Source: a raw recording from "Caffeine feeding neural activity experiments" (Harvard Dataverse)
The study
The authors image axons in the cervical connective, which links brain and nerve cord, in five starved, tethered adult female Drosophila before, during and after they drink sucrose alone or sucrose with a low or high caffeine dose.

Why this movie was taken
It is an unfed baseline trial of the one sucrose-only fly, starved 21-23 h, on an air-supported ball, starting 11 min before its feeding trial. No food or stimulus is stated for this trial. All neurons express GCaMP6f (calcium) and tdTomato (anatomy). Top left: two-photon cross-section, GCaMP green, tdTomato magenta, dorsal up (inferred), not motion-corrected; 0.48 µm/px across, about 0.5 vertically (inferred). Axons appear as ellipses; the paired giant fibres lie at the dorsal midline. Top right: motion-corrected GCaMP dF/F, black 0 or less, blue 40%, red 100%, orange 200%, yellow 300%, white 400% or more, relative to this trial's dim frames; residual motion can mimic signal, mainly at edges. Bottom: synchronised side camera, head right, no scale. 243 frames, 0.986 s each, 0-239.5 s; each averages 16 scans, so moving legs or ball blur and steps are not resolved.

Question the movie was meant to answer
Before feeding, does calcium signal in the connective change over the trial, where, and does any change coincide with the fly's movement?

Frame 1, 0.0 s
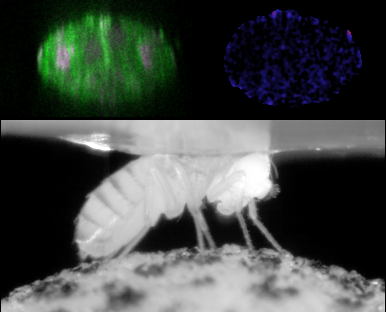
The cervical connective carries nearly all neural traffic between the fly's brain and ventral nerve cord. Descending axons bring commands for walking, grooming and posture to the motor circuits of the legs, and ascending axons report limb movement and behavioural state back to the brain. When an axon fires, calcium enters through voltage-gated channels and binds GCaMP6f, which brightens, while calcium-insensitive tdTomato marks anatomy and helps expose movement of the tissue. Because all neurons carry both reporters, descending and ascending signals are mixed here. The trial asks what this population does in a hungry fly before it is offered sugar, and whether its calcium follows movement.

The connective is now near its resting calcium level: dF/F is only low, scattered speckle across the cross-section, averaging about 7%. The few stronger spots, one dorsolateral and one at the dorsal midline, reach 65-80% but sit on the rim, where residual motion is a possible cause. Resting GCaMP is nonetheless visible in most of the tract, so low dF/F does not mean silent axons. Two darker profiles flanking the dorsal midline are probably the giant fibres, and a tdTomato-rich patch lies on each side. The fly stands with its visible legs sharply resolved on the ball, while its mouthparts, partly out and blurred at the tip, are already moving within this one-second average.

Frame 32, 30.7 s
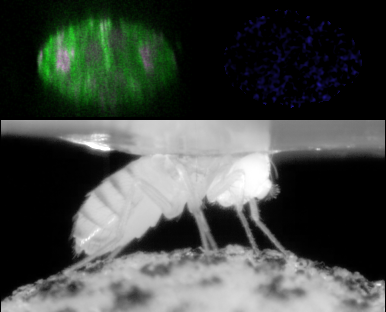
The hungry fly extends and retracts its proboscis again and again with no stated food present, while its connective stays near resting calcium. The mouthparts are out or moving in most one-second averages, folding only briefly at about 14.8, 18-19 and 30 s.

Proboscis motor neurons sit in the brain's subesophageal zone and leave through the labial and pharyngeal nerves [PMC5315463], so their firing need not cross the neck. That probably explains why tract-wide dF/F averages only about 1% higher with the mouthparts out than folded; brief or sparse firing could still be missed. Hunger may promote the extensions, but this trial cannot test that.

The largest rise comes at 2-3 s, as a hind leg is repositioned backward and the abdomen lifts slightly off the ball: the tract-wide average reaches about 13%, and one dorsal midline bundle stands at 65-80% through the first 3 s. That bundle brightens again to about 75% at 12.9 s, during an extension. These could be a few axons carrying posture or arousal, but the tissue also settles by about 1 µm at the start, so motion may contribute. Signal then sinks to its faintest near the end.

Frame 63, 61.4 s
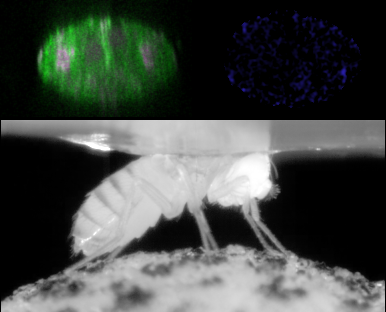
The fly keeps extending its proboscis while its legs hold still, and its connective stays near resting calcium apart from one brief spot. The mouthparts come out in at least six short bouts, at about 32-33, 38-39, 43.5-44.5, 47.5-50.5, 53-54 and 56-57 s, and fold against the head between them. Tract-wide dF/F stays below 8% throughout and averages only about 1% higher with the mouthparts out.

At 56.4 s, as one extension begins, a compact dorsolateral spot on one side reaches about 60% for a single one-second average. tdTomato at that site does not change, so a few axons probably fired. The spot flickers weakly again, at about 40%, at 60.4 s, when one foreleg steps forward beside its partner.

In other flies, some ascending neurons integrate proboscis extensions over more than 10 s [PMC10076225], so the nerve cord can carry such signals even though the motor neurons are in the brain. Five earlier bouts without the spot make a simple proboscis report unlikely. A descending command or posture signal linked to the coming foreleg step is another possibility, but one brief event cannot separate these. Most of the tract remains near baseline.

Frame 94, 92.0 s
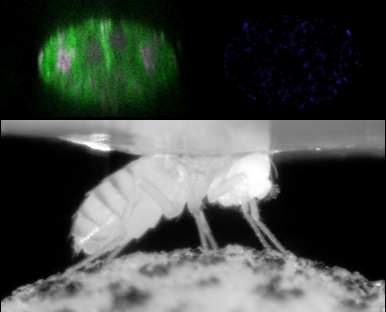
The fly extends its proboscis in three bouts while its legs barely move, and a few dorsolateral axons become active on the side opposite the earlier brief spot. The mouthparts are out almost continuously from about 64 to 76 s, and again at 82-83 and 89-90 s, and are folded between.

The opposite dorsolateral spot appears at about 30% by 80-81 s, while the mouthparts are still folded and the legs planted. It climbs to about 65% during the extension at 82.1 s, then peaks near 80% at 86.1 s with the mouthparts folded again, and is still at about 40% at 92.0 s. Over these seconds GCaMP at the site rises by most of its resting value while tdTomato rises only about a tenth, so this is mainly calcium rather than tissue motion.

Ten seconds or more of signal far outlasts GCaMP6f's usual subsecond decay, so these axons probably keep firing. In other flies, some ascending neurons integrate proboscis extensions over more than 10 s [PMC10076225], but this spot begins before its nearest extension and was absent during the longest bout. A slower state, such as rest or posture, fits at least as well.

Tract-wide signal averages only about 1% higher with the mouthparts out, which slight neck movement could explain.

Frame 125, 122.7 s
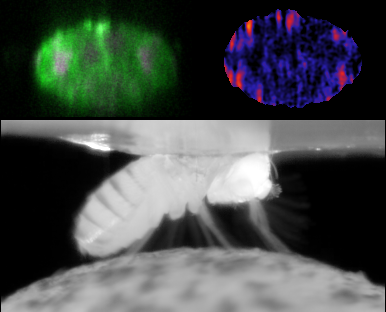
The fly has begun to walk, and calcium signal now rises across much of its connective, the largest change so far. The ball and legs start to move at 121.7 s with dF/F still near baseline; by 122.7 s the legs and ball blur, and foreleg strokes leave faint streaks ahead of the head. Bundles at the dorsal midline and along both dorsolateral and ventrolateral margins reach about 80-170%, with a weaker rise inside.

Descending walking drive and ascending reports of leg movement or walking state probably both contribute; in other flies, walking is the most commonly encoded behaviour among both descending [PMC9605690] and ascending neurons [PMC10076225]. Walking also shifts and blurs the tissue, so the edge signals are less certain. The probable giant fibres show little rise, as expected for escape neurons.

Before walking, about nine further proboscis extensions, from 93 to 121 s, raise only weak speckle. The opposite dorsolateral spot stays on for most of this, reaching about 110% at 100.0 s during an extension and about 60% at 101.9 s with the mouthparts folded. It is gone by 107 s although the extensions continue, which argues against a simple link to the proboscis.

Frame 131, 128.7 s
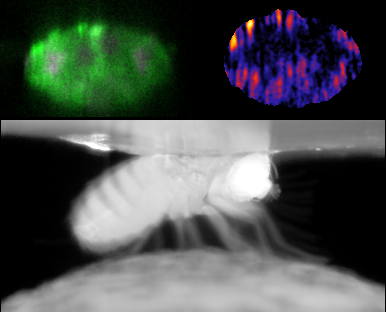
The fly pauses between two bouts of vigorous leg movement, and the calcium along the margins of its connective falls and rises with them. By 124.7 s the ball is fully blurred and dF/F peaks, reaching about 180% along both ventrolateral margins. At 125.7-126.7 s the ball is nearly still and the middle and hind legs are planted, but the forelegs keep sweeping in front of the head, perhaps reaching or grooming. The streaks I called foreleg strokes at 122.7 s may therefore not all have been steps.

As the ball stops, the ventrolateral signal falls by more than half over about 3 s, probably because axons tied to whole-body walking fire less and GCaMP clears. The ventral interior instead holds most of its signal, and dorsolateral axons on one side and dorsal midline bundles also stay raised, suggesting a link to foreleg movement or sustained arousal. In other flies, descending neurons that encode head grooming lie mainly in the ventral connective [PMC9605690], so some of these ventral axons may drive the foreleg sweeps.

At 128.7 s legs, ball and abdomen blur again; the dorsolateral spots exceed 250-300%, while the margins only begin to recover. The connective also shifts sideways by up to about 5 µm, so motion may contribute, though interior signal is harder to explain as an edge effect. The probable giant fibres stay dark.

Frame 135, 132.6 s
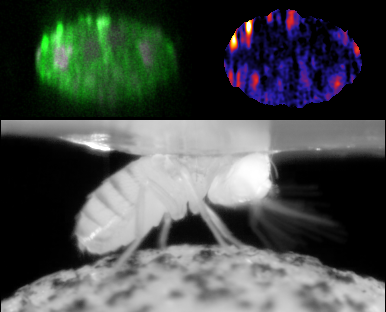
The fly walks for about 3 s and then stops, and the connective again separates into axons that follow whole-body walking and axons that stay active through the pause. From 129.6 to 131.6 s the legs and ball blur, and ventral, ventrolateral and both lateral bundles reach about 100-200% or more. By 132.6 s the ball is sharp and the middle and hind legs are planted. Ventrolateral and ventral interior signal falls by 40-45% within about a second, as expected if walking-related axons stop firing and GCaMP6f clears.

The dorsolateral axons on one side stay at roughly 300-400%, and a dorsal midline bundle stays raised. The forelegs sweep ahead of the head in both phases, so these axons could carry foreleg commands or feedback, or sustained arousal. The ventral interior, which held up in the earlier pause while the forelegs swept at head height, falls this time as the sweeps drop lower. It may therefore follow raised sweeps as well as walking. The tissue shifts sideways and streaks at the stop, so exact amplitudes are uncertain. The probable giant fibres stay dark.

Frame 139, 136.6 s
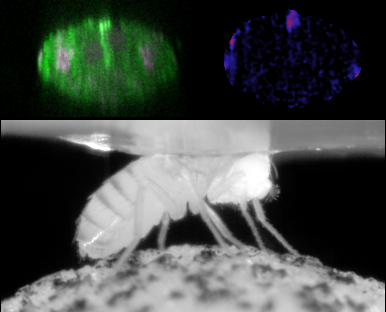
The fly puts its forelegs down and becomes still, and the axons that had stayed active through both pauses now quieten too. The forelegs are low at 133.6 s, are nearly planted at 134.6 s apart from a faint streak, and hold still from 135.6 s. Over the same seconds the dorsolateral signal falls from 300-400% to about 100% at the margin, while its inner neighbour drops below 100% by 134.6 s and is almost gone a second later. The remaining ventral signal also clears, leaving most of the tract near baseline.

This timing favours foreleg commands or feedback for the dorsolateral axons, especially the inner one, though falling arousal would look similar. One dorsal midline bundle fades more slowly and remains near 70% at 136.6 s, about a second after the legs settle. Its gradual fall over several seconds is slower than GCaMP6f's usual decay after brief firing, so its axons probably keep firing, perhaps carrying posture or a lingering state; slow clearance of a large calcium load is an alternative. The weak lateral rim patches may be residual motion.

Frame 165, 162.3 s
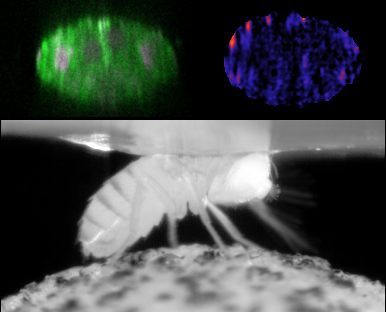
The fly has started moving its forelegs again without obvious walking, and the dorsolateral axons on the previously active side are responding. First, the dorsal midline bundle loses most of its signal by 140.5 s and the tract stays near baseline. One foreleg moving at 145.5 s and partly extended mouthparts at 149-156 s bring no clear calcium rise.

From 154.4 s the forelegs lift off the ball and sweep low together, probably rubbing. Only weak lateral and midline patches accompany this, plus one dorsolateral flicker of about 80% at 157.4 s. At 161.3 s the sweeps reach head level. Within that same second the inner dorsolateral axons jump to about 200-250%, their marginal neighbour and the opposite dorsolateral margin pass 100%, and ventral and ventrolateral axons rise to about 60-70%. At 162.3 s the inner axons dip while the marginal ones climb to about 150%.

This supports a foreleg link for the dorsolateral axons, but they do not follow every foreleg movement; they may encode reaching or head grooming, vigour, or rising arousal. The ventral rise with the ball still resolved means my walking-linked group is not exclusive to walking, although tissue motion could contribute. The probable giant fibres stay dark.

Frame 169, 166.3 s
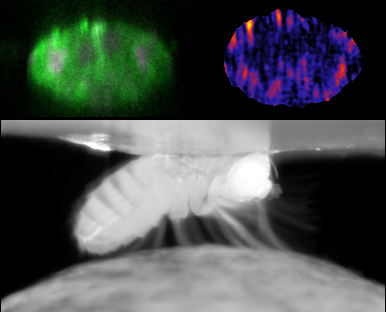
The fly moves from sweeping its forelegs to walking, and its connective moves from a few active axons to a broad population response. From 162.3 to 165.3 s the middle and hind legs stay planted while the forelegs sweep in front of the head. The inner dorsolateral axons hold at about 150-210%, while their marginal neighbour fades from about 150% to 50%, so the two may carry different signals. The sustained inner response strengthens its foreleg link.

At 166.3 s the ball and all visible legs blur; both ventrolateral bundles, the ventral interior and a dorsal midline bundle rise to roughly 80-150%, and the inner dorsolateral spot nears 270%. This repeats the walking pattern, probably combining descending drive with leg feedback. The probable giant fibres show no distinct rise.

Ventral interior patches reach about 70-80% by 164.3-165.3 s, before walking is obvious. In other flies, descending neurons that encode head grooming lie mainly in the ventral connective [PMC9605690], so these axons may simply drive the vigorous foreleg sweeps; preparatory drive or bracing remain possible. The connective moves sideways by 3-5 µm from 163.3 s, so motion may also contribute.

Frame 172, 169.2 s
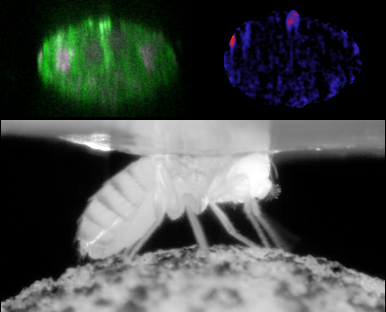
The fly stops walking and then lowers its forelegs, and its connective shuts down in much the same order as at the last stop. At 167.3 s, as the ball slows, calcium is at its broadest for this bout: the ventral interior and both ventrolateral bundles reach about 80-120%, and the marginal dorsolateral axons near 300%. By 168.2 s the ball is sharp, the middle and hind legs are planted, and ventral signal is falling while the forelegs still sweep. At 169.2 s only a faint foreleg streak remains, and most of the tract is near baseline.

The inner dorsolateral axons hold at about 160-240% during the last sweeps, then almost clear. Their marginal neighbour peaks later and remains near 100%, supporting two separate signals, though a rim spot is vulnerable to the tissue shift seen here. Of the dorsal midline bundles, one clears and the other stays near 75%. Repeated persistence suggests continued firing tied to posture or arousal; slow calcium clearance remains possible. The probable giant fibres stay dark.

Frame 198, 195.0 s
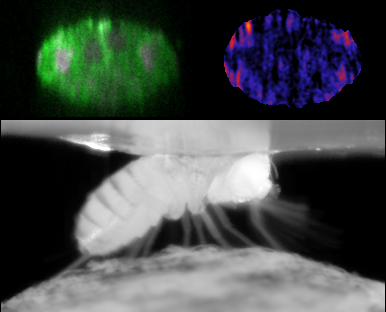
The hungry fly keeps moving its forelegs low in front of its body with little response from the usual axons, then walks and recruits a broad set. At 171.2 s a large low foreleg swing, with a middle-leg step and a slip of the ball, brings the inner dorsolateral axons to only about 60%. The streaks then stay low, and the dorsal midline bundle finishes clearing.

From about 175 to 184 s the small dorsolateral spot on the less active side, seen earlier while the fly stood, is raised again at about 45-90%, and it returns near 191-193 s. GCaMP roughly doubles at its site while tdTomato rises only 10-20%, so a few axons probably fire tonically when the fly is planted.

At 185.1 s the forelegs sweep to head height while the ball blurs partly; dorsolateral axons on both sides pass 100%, with a weak ventral rise, and the signal fades over the next 2 s as the sweeps drop. By 191.0 s the forelegs are together off the ball, probably rubbing, and the usual axons are near baseline. They probably follow large, raised sweeps or overall vigour rather than foreleg movement in general.

At 195.0 s walking blurs the legs and ball. The inner dorsolateral axons reach about 170-190%, and the opposite dorsolateral and both ventrolateral margins about 80-100%. The weaker, diffuse interior rise makes margin motion an insufficient explanation. The probable giant fibres remain dark.

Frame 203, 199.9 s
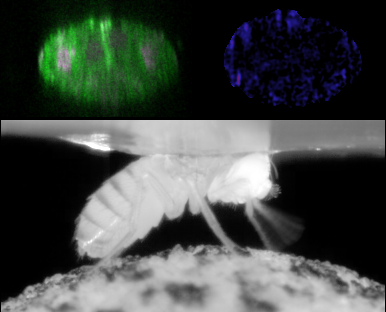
The fly stops walking, lowers its foreleg sweeps, and its connective quietens over about 3 s. The ball resolves briefly at 196.0 s and blurs again at 196.9 s, yet the dorsolateral axons on the usual side hold near 160-200%, with ventrolateral axons near 75-90%, so this brief slowing does not separate the groups.

By 197.9 s the ball is nearly sharp and the visible middle leg is planted, but ventral interior patches still reach about 70%. At 198.9 s, as the sweeps drop, the inner dorsolateral axons fall to about 50%, while their marginal neighbour and ventrolateral spots outlast them. The ventral-first shutdown order I described is therefore not fixed; ventral axons may also serve bracing or foreleg effort, or their calcium may clear more slowly.

At 199.9 s the forelegs still move low while most of the tract is near baseline, strengthening the link to raised sweeps or vigour. The dorsal midline bundles remain only weakly raised, so their strong persistence does not follow every bout.

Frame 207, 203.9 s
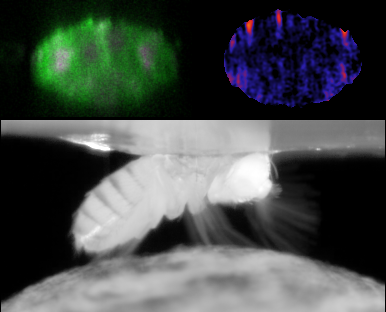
The fly goes from standing almost still to walking within about a second, and its connective switches just as abruptly from near baseline to a broad response. From 199.9 to 202.9 s one foreleg stays planted while the other makes small, low movements. These nearly stop at 201.9 s and resume at 202.9 s, when dF/F is at its faintest, again separating low foreleg movement from the calcium response.

At 203.9 s the legs and ball blur, and forelegs sweep to head height. Dorsolateral axons on both sides and one dorsal midline bundle reach about 100-160%, and both ventrolateral bundles about 70-80%, with a weaker diffuse interior rise. This probably mixes descending drive with leg feedback. No early ventral rise appears, so the possible preparatory signal before the 166.3 s bout is not a consistent precursor at this time resolution.

The dorsolateral response is more two-sided than in the last bout, but the connective smears within this average, so motion may inflate these rim spots. The probable giant fibres show no distinct rise.

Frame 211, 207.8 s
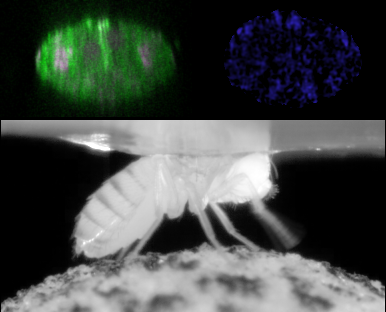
The fly stops walking but keeps its forelegs sweeping, and its connective shifts from a broad response to a smaller set of axons tied to that effort. From 204.9 s the ball is sharp and the middle and hind legs stay planted while the forelegs sweep at head height. The dorsolateral axons on the usual side climb to about 400% at 205.9 s, higher than during the preceding walking, while the ventrolateral margins weaken. GCaMP at that spot rises several-fold while tdTomato does not change, so motion cannot explain it.

Ventral interior axons hold or slightly strengthen, with patches at about 60-70% through 206.8 s, after walking stops. This further supports a role in foreleg effort; in other flies, descending neurons that encode head grooming lie mainly in the ventral connective [PMC9605690].

At 206.8 s the sweeps begin to drop; by 207.8 s the forelegs move only low, probably rubbing, and nearly all signal has cleared, including the dorsolateral axons. Their fall from about 170-200% within a second fits GCaMP6f decay after firing stops, making slow clearance a weaker explanation for their earlier persistence. The probable giant fibres stay dark.

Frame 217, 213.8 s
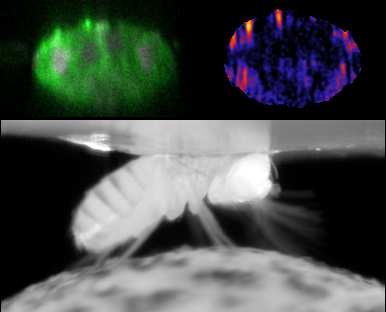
The fly goes from low foreleg movement to walking, and its connective recruits axons in steps. Through 209.8 s the forelegs move low, probably rubbing, while dF/F sinks to its faintest speckle. At 210.8 s one dorsal midline bundle rises to about 80%; GCaMP there is up by half while tdTomato rises much less, so calcium is the better explanation. It has dimmed by 211.8 s, when the foreleg sweeps widen and the small dorsolateral spot on the less active side reaches about 70-95%. The midline axons could carry arousal or preparatory drive, but earlier bouts showed no consistent precursor. The dorsolateral spot has brightened before without walking following, so it is a poor candidate for preparation.

At 212.8 s the ball and legs blur; the inner dorsolateral axons on the usual side reach about 300% and the opposite side about 150%. Ventrolateral bundles lag, climbing from about 70% to 100-110% by 213.8 s with a weaker interior rise. The lag may reflect leg feedback building during walking, or GCaMP accumulating calcium. The tissue shifts and smears, so rim amplitudes are uncertain. The probable giant fibres stay dark.

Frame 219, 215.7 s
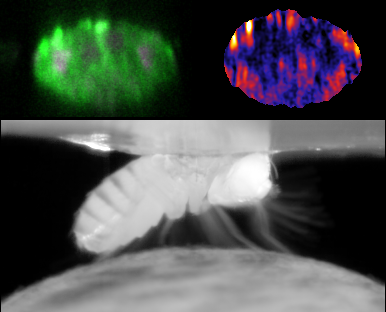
The fly walks harder, and its connective goes from a few strongly active bundles to a population-wide response over about 2 s. At 213.8 s the ball is only partly blurred, whereas at 214.8-215.7 s the ball and legs smear strongly while forelegs still sweep ahead of the head. The inner dorsolateral axons on the usual side reach about 400% first, and their marginal neighbour follows by 215.7 s, again suggesting separate signals. The opposite dorsolateral margin climbs to about 200-300%, and ventrolateral and central ventral interior axons to about 100% or more.

The interior rise argues against edge motion alone. Growing descending drive and leg feedback probably recruit more axons; because GCaMP6f responds within a fraction of a second, slow calcium accumulation now looks a weaker explanation for the earlier lag.

The dorsal midline bundles also diverge: the first weakens as its neighbour brightens, including in uncorrected GCaMP, so they probably carry different signals. The probable giant fibres stay dark.

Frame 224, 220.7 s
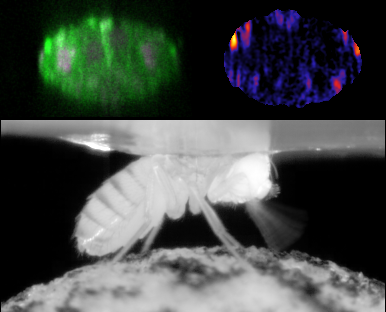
The fly keeps walking for about 4 s more, and its connective holds a broad calcium response throughout, then loses most of it over about 2 s as the fly slows and stops. From 215.7 to 218.7 s the ball and legs stay blurred; ventrolateral bundles strengthen to about 170-230% at 218.7 s. Because GCaMP6f usually decays in under a second, this plateau probably means continued firing through walking, not just a start command.

At 219.7 s the hind legs begin to resolve and ventral signal weakens, more on the usual dorsolateral side. By 220.7 s the ball is sharp, the middle and hind legs are planted and the forelegs sweep below head height. The ventral interior is nearly clear on average, and the inner dorsolateral axons drop to about 125%. Walking and raised sweeps end almost together, so this stop cannot separate them.

Marginal dorsolateral axons again outlast their inner neighbours, at about 300%, though rim motion remains possible. The dorsal midline bundles fade too, unlike after earlier bouts. The probable giant fibres stay dark.

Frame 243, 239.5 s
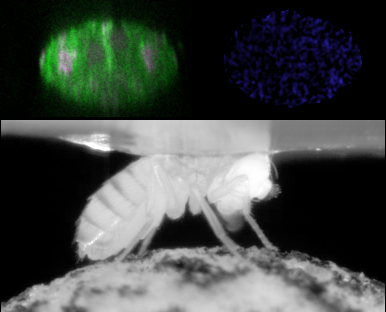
The fly settles into standing, and its connective returns to near resting calcium within about 3 s of the stop. The visible foreleg is planted by 221.7 s, and by 223.7 s the usual dorsolateral, ventral and dorsal midline axons have nearly cleared, so all these groups quieten when effort ends.

One small dorsolateral spot on the opposite side does not follow: it rises to about 150% at 224.7-226.6 s, about 3 s after the legs settle, is near 80% at 229.6 and 233.6 s, and is gone by 235.5 s. GCaMP there roughly triples while tdTomato rises only about a quarter, so this is mainly calcium. The same site brightened while the fly stood at 80-105 s and made low foreleg movements at about 175-184 s. A few axons therefore fire for many seconds with little or no limb movement. In other flies, some ascending and descending axons encode resting [PMC10076225; PMC9605690], but this one is silent for much of the standing time, so posture or another state may be involved.

The mouthparts are nearly folded at 229.6 s, when dF/F is faintest, and out at 233.6 and 239.5 s, with only weak diffuse speckle. This repeats the earlier pairing, which slight neck movement could explain.

Before feeding, then, calcium does change, mostly with walking and raised foreleg sweeps and little with proboscis extension. Which axons descend or ascend remains unresolved.

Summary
The cervical connective carries descending commands from the brain and ascending reports of movement and state from the nerve cord. In this hungry fly it stays near resting calcium for about two minutes, even as the proboscis extends some twenty times or more. The exceptions are small: a dorsal midline bundle in the first 13 s, a brief dorsolateral flicker at 56.4 s, and a spot on the opposite dorsolateral side that stays on from about 80 to 105 s. Proboscis motor neurons lie in the brain, so their firing need not cross the neck.

From 122.7 s the fly alternates vigorous movement with pauses. Walking at 128.7, 166.3, 195.0, 203.9 and 212.8-218.7 s coincides with broad dorsolateral, ventrolateral and ventral interior rises, probably combining descending drive with leg feedback. When the fly stops walking but keeps sweeping its raised forelegs, a dorsolateral group on one side and part of the ventral interior stay active while the ventrolateral margins fade. Low foreleg movements raise little (207.8 s). Most signal clears within 1-3 s of stopping, and the tract is near baseline by 239.5 s. The probable giant fibres rise less than most of the tract, as expected without escape.

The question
Yes: calcium rises and falls during this unfed trial. It is near baseline at 0.0, 207.8 and 239.5 s, averaging under 10% dF/F, and averages about 30-50% in the strongest walking seconds. It rises along dorsolateral, ventrolateral and dorsal midline bundles and in the ventral interior at 128.7 and 166.3 s, while legs and ball blur. Repeated bouts, rapid clearing, interior signal and steady tdTomato at the main dorsolateral spot make the link to walking and raised foreleg sweeps clear. Proboscis extension adds only about 1% dF/F on average, which neck movement could explain.

The movie answers the question only partly. Tissue motion makes rim amplitudes uncertain, one-second averages hide who leads, and pan-neuronal labelling mixes descending with ascending axons. This is also one trial from one fly.

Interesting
1. The inner dorsolateral axons on one side respond to raised sweeps with the ball still (typically about 170%) but much less to low movements (about 45%), and peak at 205.9 s after walking stops. Ventral interior axons also outlast walking during such sweeps (125.7-126.7 and 204.9-206.8 s), where other work places head-grooming descending neurons [PMC9605690]. They may encode foreleg reach, grooming, vigour or arousal. The same order and the same dominant side recur in this fly after feeding, though with only four such frames. I am fairly confident of the association, less so of the asymmetry, which a tilted imaging plane could produce. Test with sparse driver lines, faster imaging and 3D tracking of both forelegs.

2. One dorsal midline bundle outlasts movement after early bouts (136.6 and 169.2 s) but not at 220.7 s, and its neighbour brightens at 210.8 s, before walking. They may carry a lingering or preparatory state. Confidence is low to moderate. Test across many bouts by aligning calcium to movement onset and offset, then silence identified axons.

3. A dorsolateral spot on the less active side fires for many seconds while the fly is planted: at 80-105, about 175-184 and 223-233 s. GCaMP there rises 80-200% while tdTomato rises 10-30%, so calcium is the likely cause. It could report posture, rest, abdominal movement or internal state; it is not a simple proboscis or rest signal, because it is off during much standing and many extensions. I am moderately confident that it is neural, but its meaning is open. Test by tracking the abdomen and joint angles during long rests and by imaging rest-encoding driver lines.

